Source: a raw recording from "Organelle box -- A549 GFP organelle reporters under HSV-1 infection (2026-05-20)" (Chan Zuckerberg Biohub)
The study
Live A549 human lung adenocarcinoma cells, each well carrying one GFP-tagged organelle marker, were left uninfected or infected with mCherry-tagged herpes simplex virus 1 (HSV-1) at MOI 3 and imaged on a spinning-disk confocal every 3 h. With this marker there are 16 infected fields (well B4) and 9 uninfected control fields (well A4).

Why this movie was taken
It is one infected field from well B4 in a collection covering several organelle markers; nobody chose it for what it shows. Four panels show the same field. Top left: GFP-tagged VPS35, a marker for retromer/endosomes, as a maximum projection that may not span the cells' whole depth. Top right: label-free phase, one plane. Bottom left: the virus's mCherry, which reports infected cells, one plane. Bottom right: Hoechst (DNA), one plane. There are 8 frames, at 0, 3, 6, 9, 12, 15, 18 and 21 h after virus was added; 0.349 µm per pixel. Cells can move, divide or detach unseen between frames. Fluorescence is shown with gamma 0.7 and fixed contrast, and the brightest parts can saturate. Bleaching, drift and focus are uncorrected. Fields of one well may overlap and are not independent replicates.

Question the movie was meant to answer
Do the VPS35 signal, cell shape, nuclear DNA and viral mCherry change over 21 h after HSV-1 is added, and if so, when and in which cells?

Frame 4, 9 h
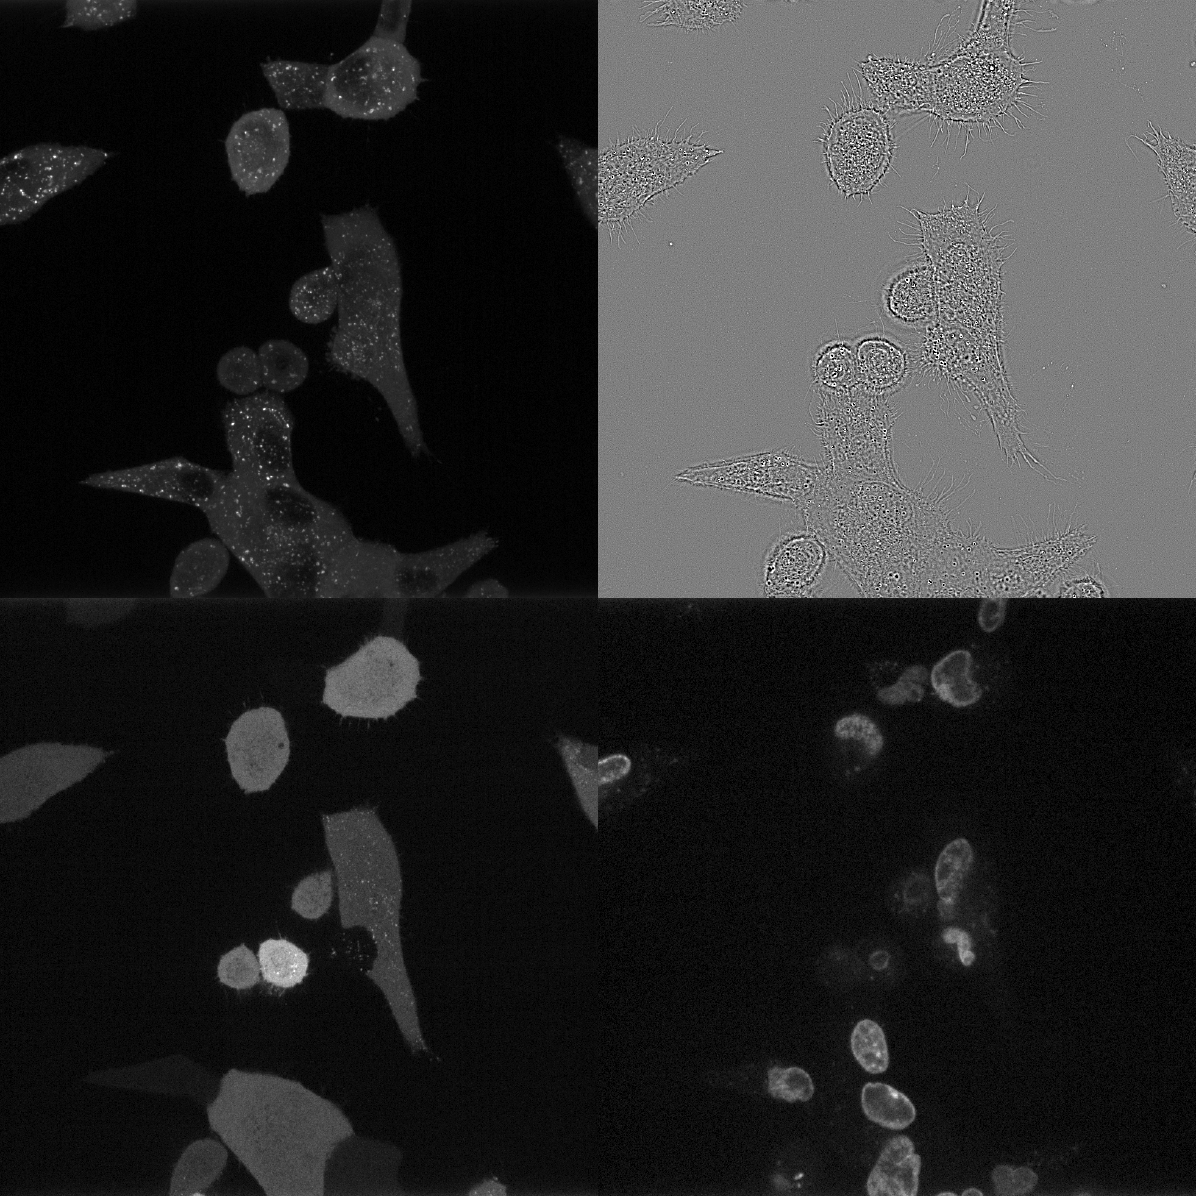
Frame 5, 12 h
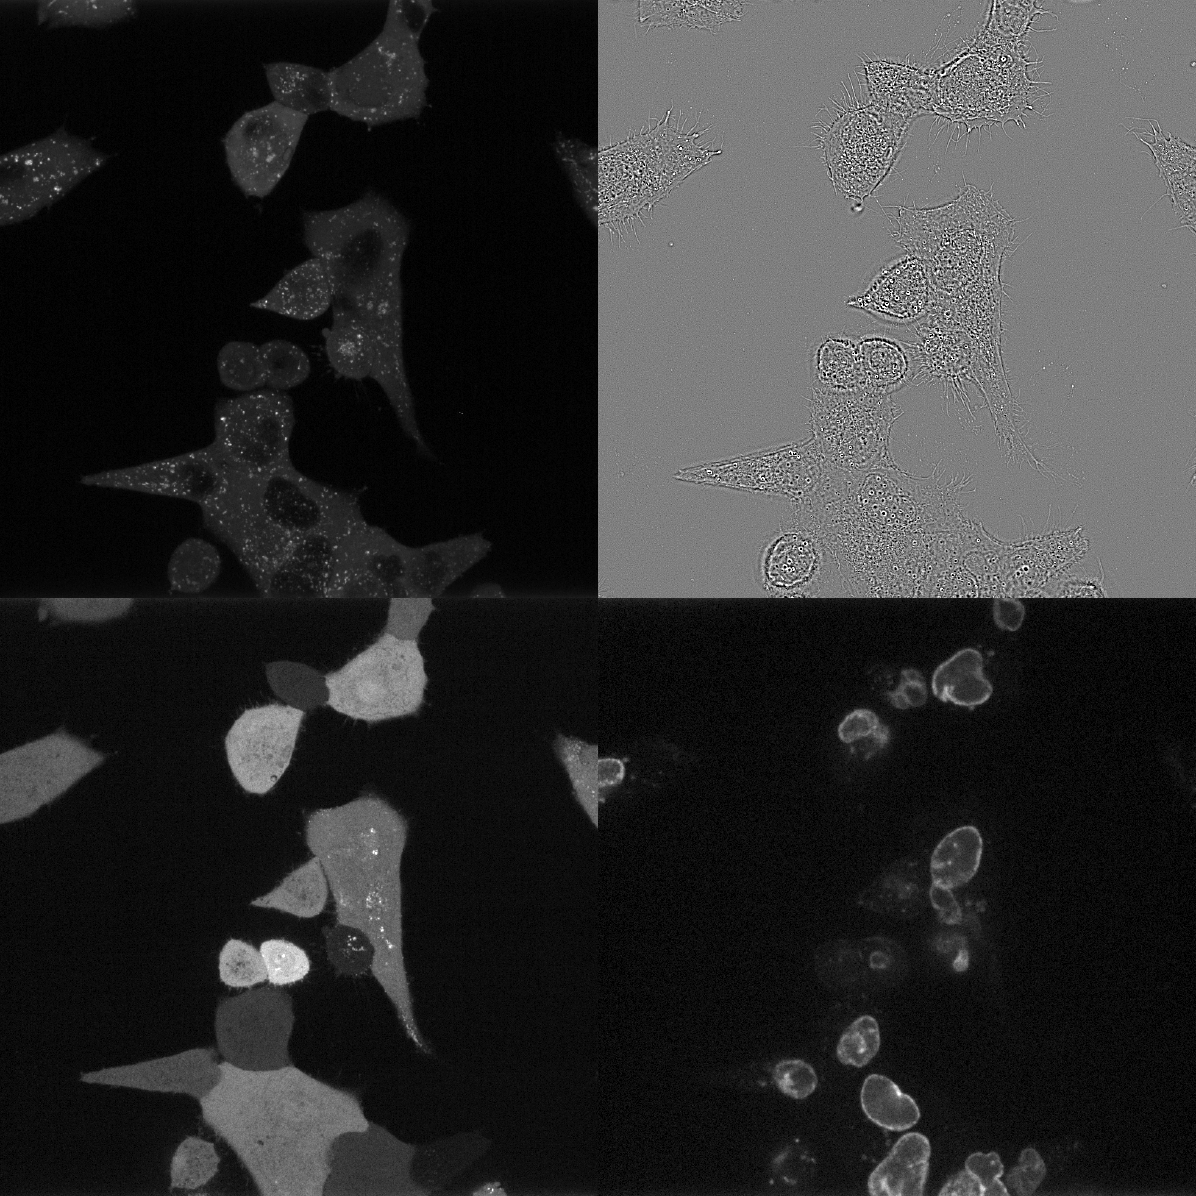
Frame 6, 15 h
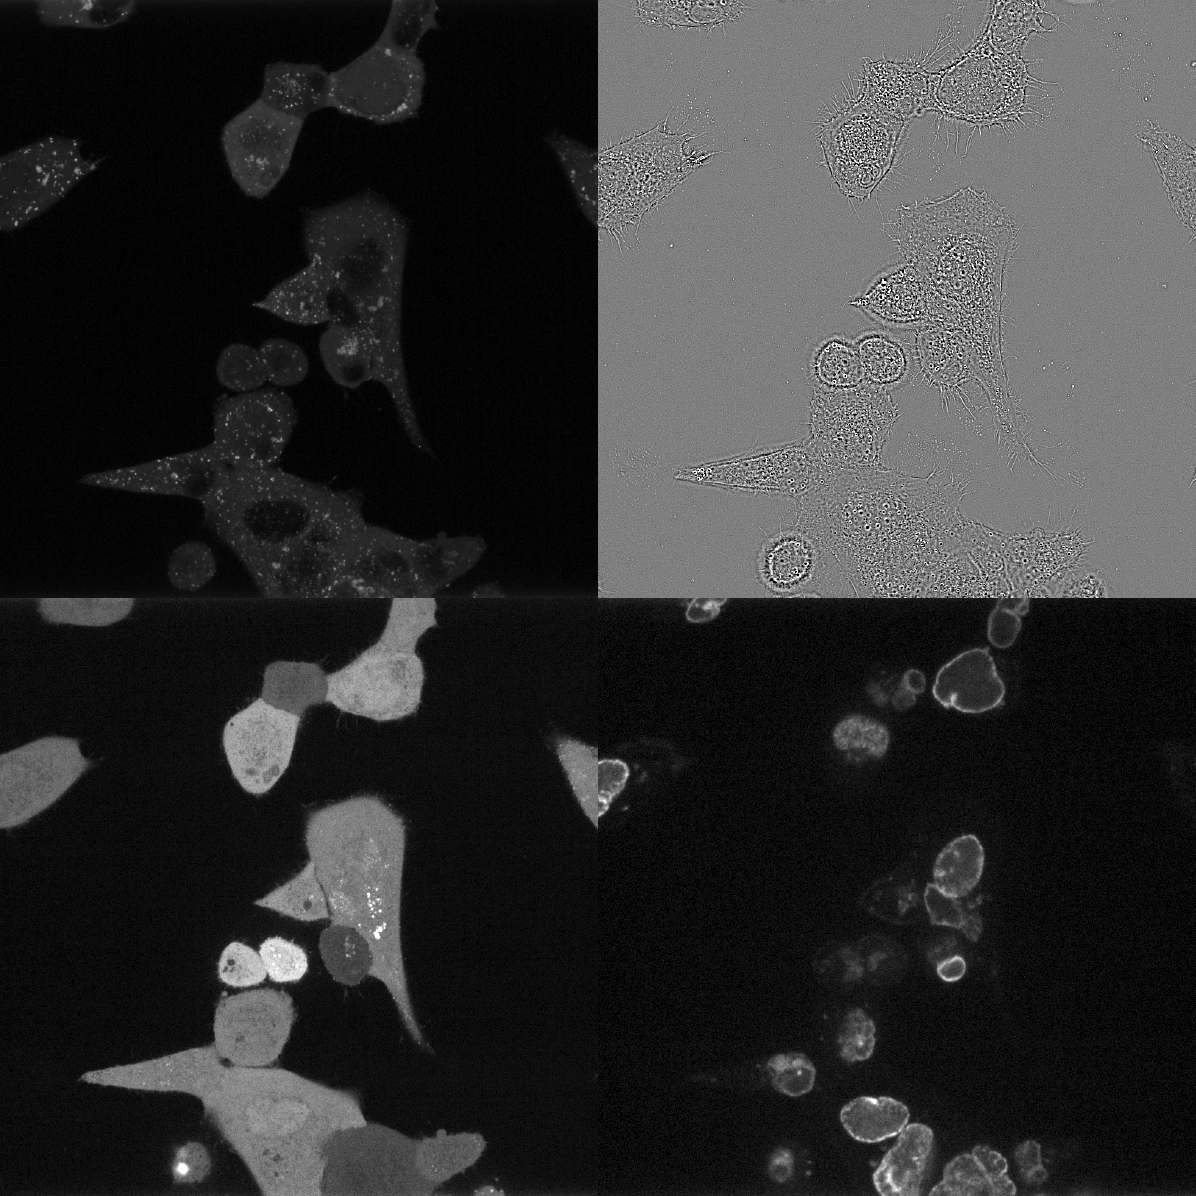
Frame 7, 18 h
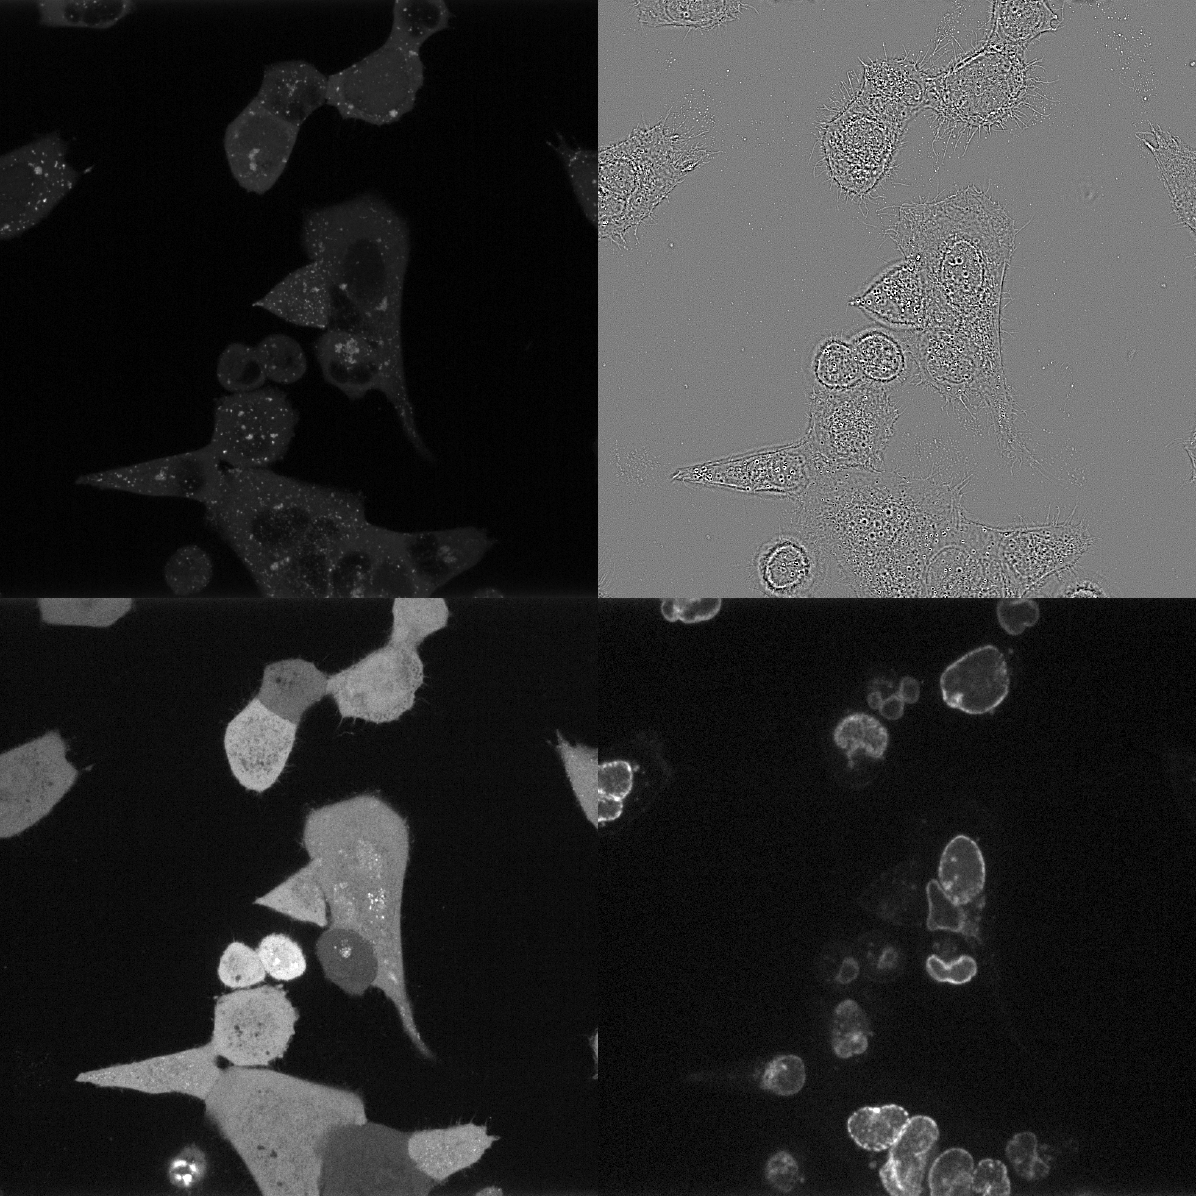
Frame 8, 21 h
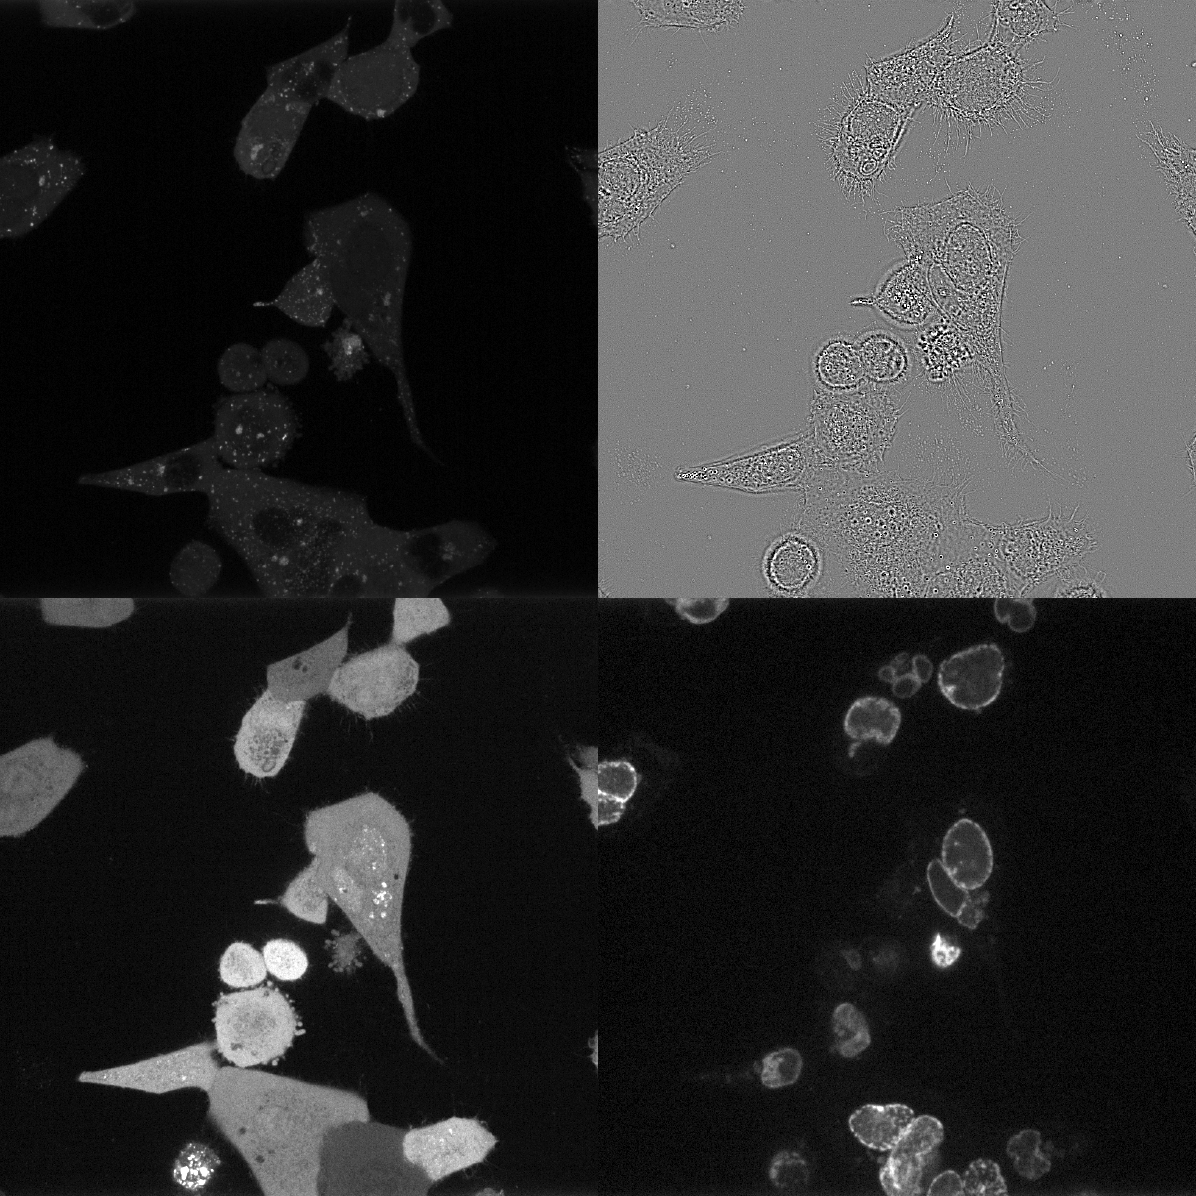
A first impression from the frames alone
Punctate mCherry appears in a neighbour with almost no diffuse mCherry, in the same two touching cells. Seen: at 9 h mCherry puncta lie in the elongated cell and in the sharply bounded, otherwise near-background neighbour. The strongest diffuse expressers do not show an equally prominent scattered array, so puncta do not simply scale with expression. From 12 to 18 h the puncta coarsen in both cells and, in the neighbour, compact beside its nucleus. Inference: the neighbour may have received tagged material from outside (incoming progeny, transferred fragments or endocytosed debris) before making its own. Two touching cells sharing the phenotype suggests a local source or transfer. Autofluorescence alone is less likely because uninfected fields lacked such puncta.

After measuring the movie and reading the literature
Red specks before red glow in two cells
In two clearly seen cells from a herpes-infected culture, bright red specks were present while the cell itself hardly glowed, but other cells glowed first, so it is not settled whether the specks came from outside or were made by the cell.

The deciding tests (z-stacks, faster imaging, organelle labels, recipients unable to make the reporter) are missing, and the one available test of local transfer came out against it. What follows is an observation with an undecided cause.

HSV-1's mCherry normally fills infected A549 cells. Here, two touching cells carry bright specks at 9 h and one is nearly dark otherwise. The small neighbour holds 11-12 spots, about thirty times the off-cell density, and none was there at 6 h. It is not wholly negative: its diffuse signal is a few grey levels above coverslip, though at background through 6 h. Specks therefore precede appreciable, not necessarily all, expression. In the elongated partner the order is reversed: faint even signal at 6 h without specks, specks at 9 h. Specks coarsen from 9 to 12 h, and a cluster is later seen beside the neighbour's nucleus, but measured spread does not shrink.

Across four infected fields of one well I see two clear near-dark speckled cells, here and in B_4_13, and one weak case in B_4_0. An automatic score found 3 of 25 near-dark cells speckled at 9 h and missed this neighbour. Speckled cells of some kind occur in all four infected fields but arrays in neither uninfected movie, so autofluorescence and bleed-through are unlikely.

Two causes are equally likely. Outside particles may be swallowed and persist because mCherry survives acid. The near-dark cells, spots near margins, and a gradient from the bright neighbour in B_4_13 favour this; the main neighbour shows no such gradient, and free particles are almost absent at 9 h, increasing only later. Alternatively, the cell's own mCherry is sorted or autophagocytosed. Diffuse-first cells in three of the four movies and cells that become dim and speckled in the same interval favour this. Cells touching a speckled cell were not enriched: 0/7 against 6/55 at 9 h, 2/20 against 8/39 at 12 h. Overlap with VPS35 is absent in the neighbour and inconsistent elsewhere. I give general outside uptake and own production about 42% each, and direct transfer about 9%.

The single mCherry plane could make a thin cell look dark, and the projected GFP outline cannot prove that spots lie inside it. The elongated cell seems to have fused with a third cell by 12 h, an inference from nuclei and boundaries.

The record reports none of this. The nearest work opened shows vesicles from HSV-1-infected cells attaching to and infecting naive cells; a review describes protein delivery by L-particles. Only specks before appreciable glow, in place, in two clear cells is left as new.

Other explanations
1) Cell-autonomous, about 42%: the cell's own first mCherry goes to lysosomes/autophagosomes or aggregates. For: diffuse-first order in the cells listed above; cells dark and spot-free at 9 h that are dim and speckled at 12 h without a speckled neighbour (field_B_4_0 top right); faint own signal in the neighbour; puncta brighten from 9 to 12 h as diffuse rises. Against: spots stand 2-6 times over a nearly absent pool in two cells; gradient in one. 2) Direct transfer from the touching cell, or debris from a third cell, about 9%. For: contact and the gradient in field_B_4_13 (1 cell). The elongated cell appears to have fused with a third cell between 6 and 9 h (two nuclei under one mCherry boundary by 12 h), inferred, not watched. Against: contact counts; no boundary gradient in the main neighbour. 3) Spots in a thin part of the elongated cell or on top of the neighbour, about 6%. Against: sharp diffuse boundary and later cluster beside the neighbour's nucleus. 4) Autofluorescence/bleed-through, about 1%. Against: bright VPS35 and Hoechst at 0-3 h give almost no red spots; two controls; neighbour correlations within the null.

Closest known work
Nearest: PMC5923088 (opened): microvesicles from HSV-1-infected oligodendroglial cells attach to, appear to enter, and can infect naive cells. Same: possible uptake of infected-cell particles before infection. Differs: isolated, dye-labelled vesicles, fixed cells. Left as new: only the in-place order, specks before appreciable reporter, in 2 clear cells, with origin unproven. PMC5742154 (opened in passages): review; L-particles deliver viral proteins to uninfected cells; no such imaging in the passages read. PMC9241892 (opened): tagged alphaherpesvirus capsids form puncta on or in already infected cells; differs: applied inoculum. PMC7948757 (opened): gC-mCherry appears late at juxtanuclear sites; would explain own-made puncta if this tag were a fusion, which the record does not specify. PMC3931630 (opened): mCherry resists acid quenching and persists in lysosomes, compatible with both explanations. PMC4621140 not available.

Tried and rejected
Contact enrichment: not supported (segmentation mis-splits cells and missed the main neighbour at 9 h). Boundary gradient: present in field_B_4_13, absent in the main neighbour. Fusion as a general cause: not general; some speckled cells have one nucleus. Overlap with VPS35 or Hoechst: weak, inconsistent, limited by projection versus single plane. Fixed-threshold spot counts in bright cells not used, shot noise inflates them. Compaction: not shown by spread. Autofluorescence: rejected with two controls. IMAGE HANDLING: GFP is a maximum projection, so 'inside the GFP outline' does not prove depth; mCherry is one plane, which could make a thin or out-of-focus cell look dark and surface spots look internal. Size reduction can merge spots; gamma 0.7 lifts dim signal, so it does not create the darkness. Three-hour sampling hides order within an interval. These could produce the apparent order, not the existence of puncta.

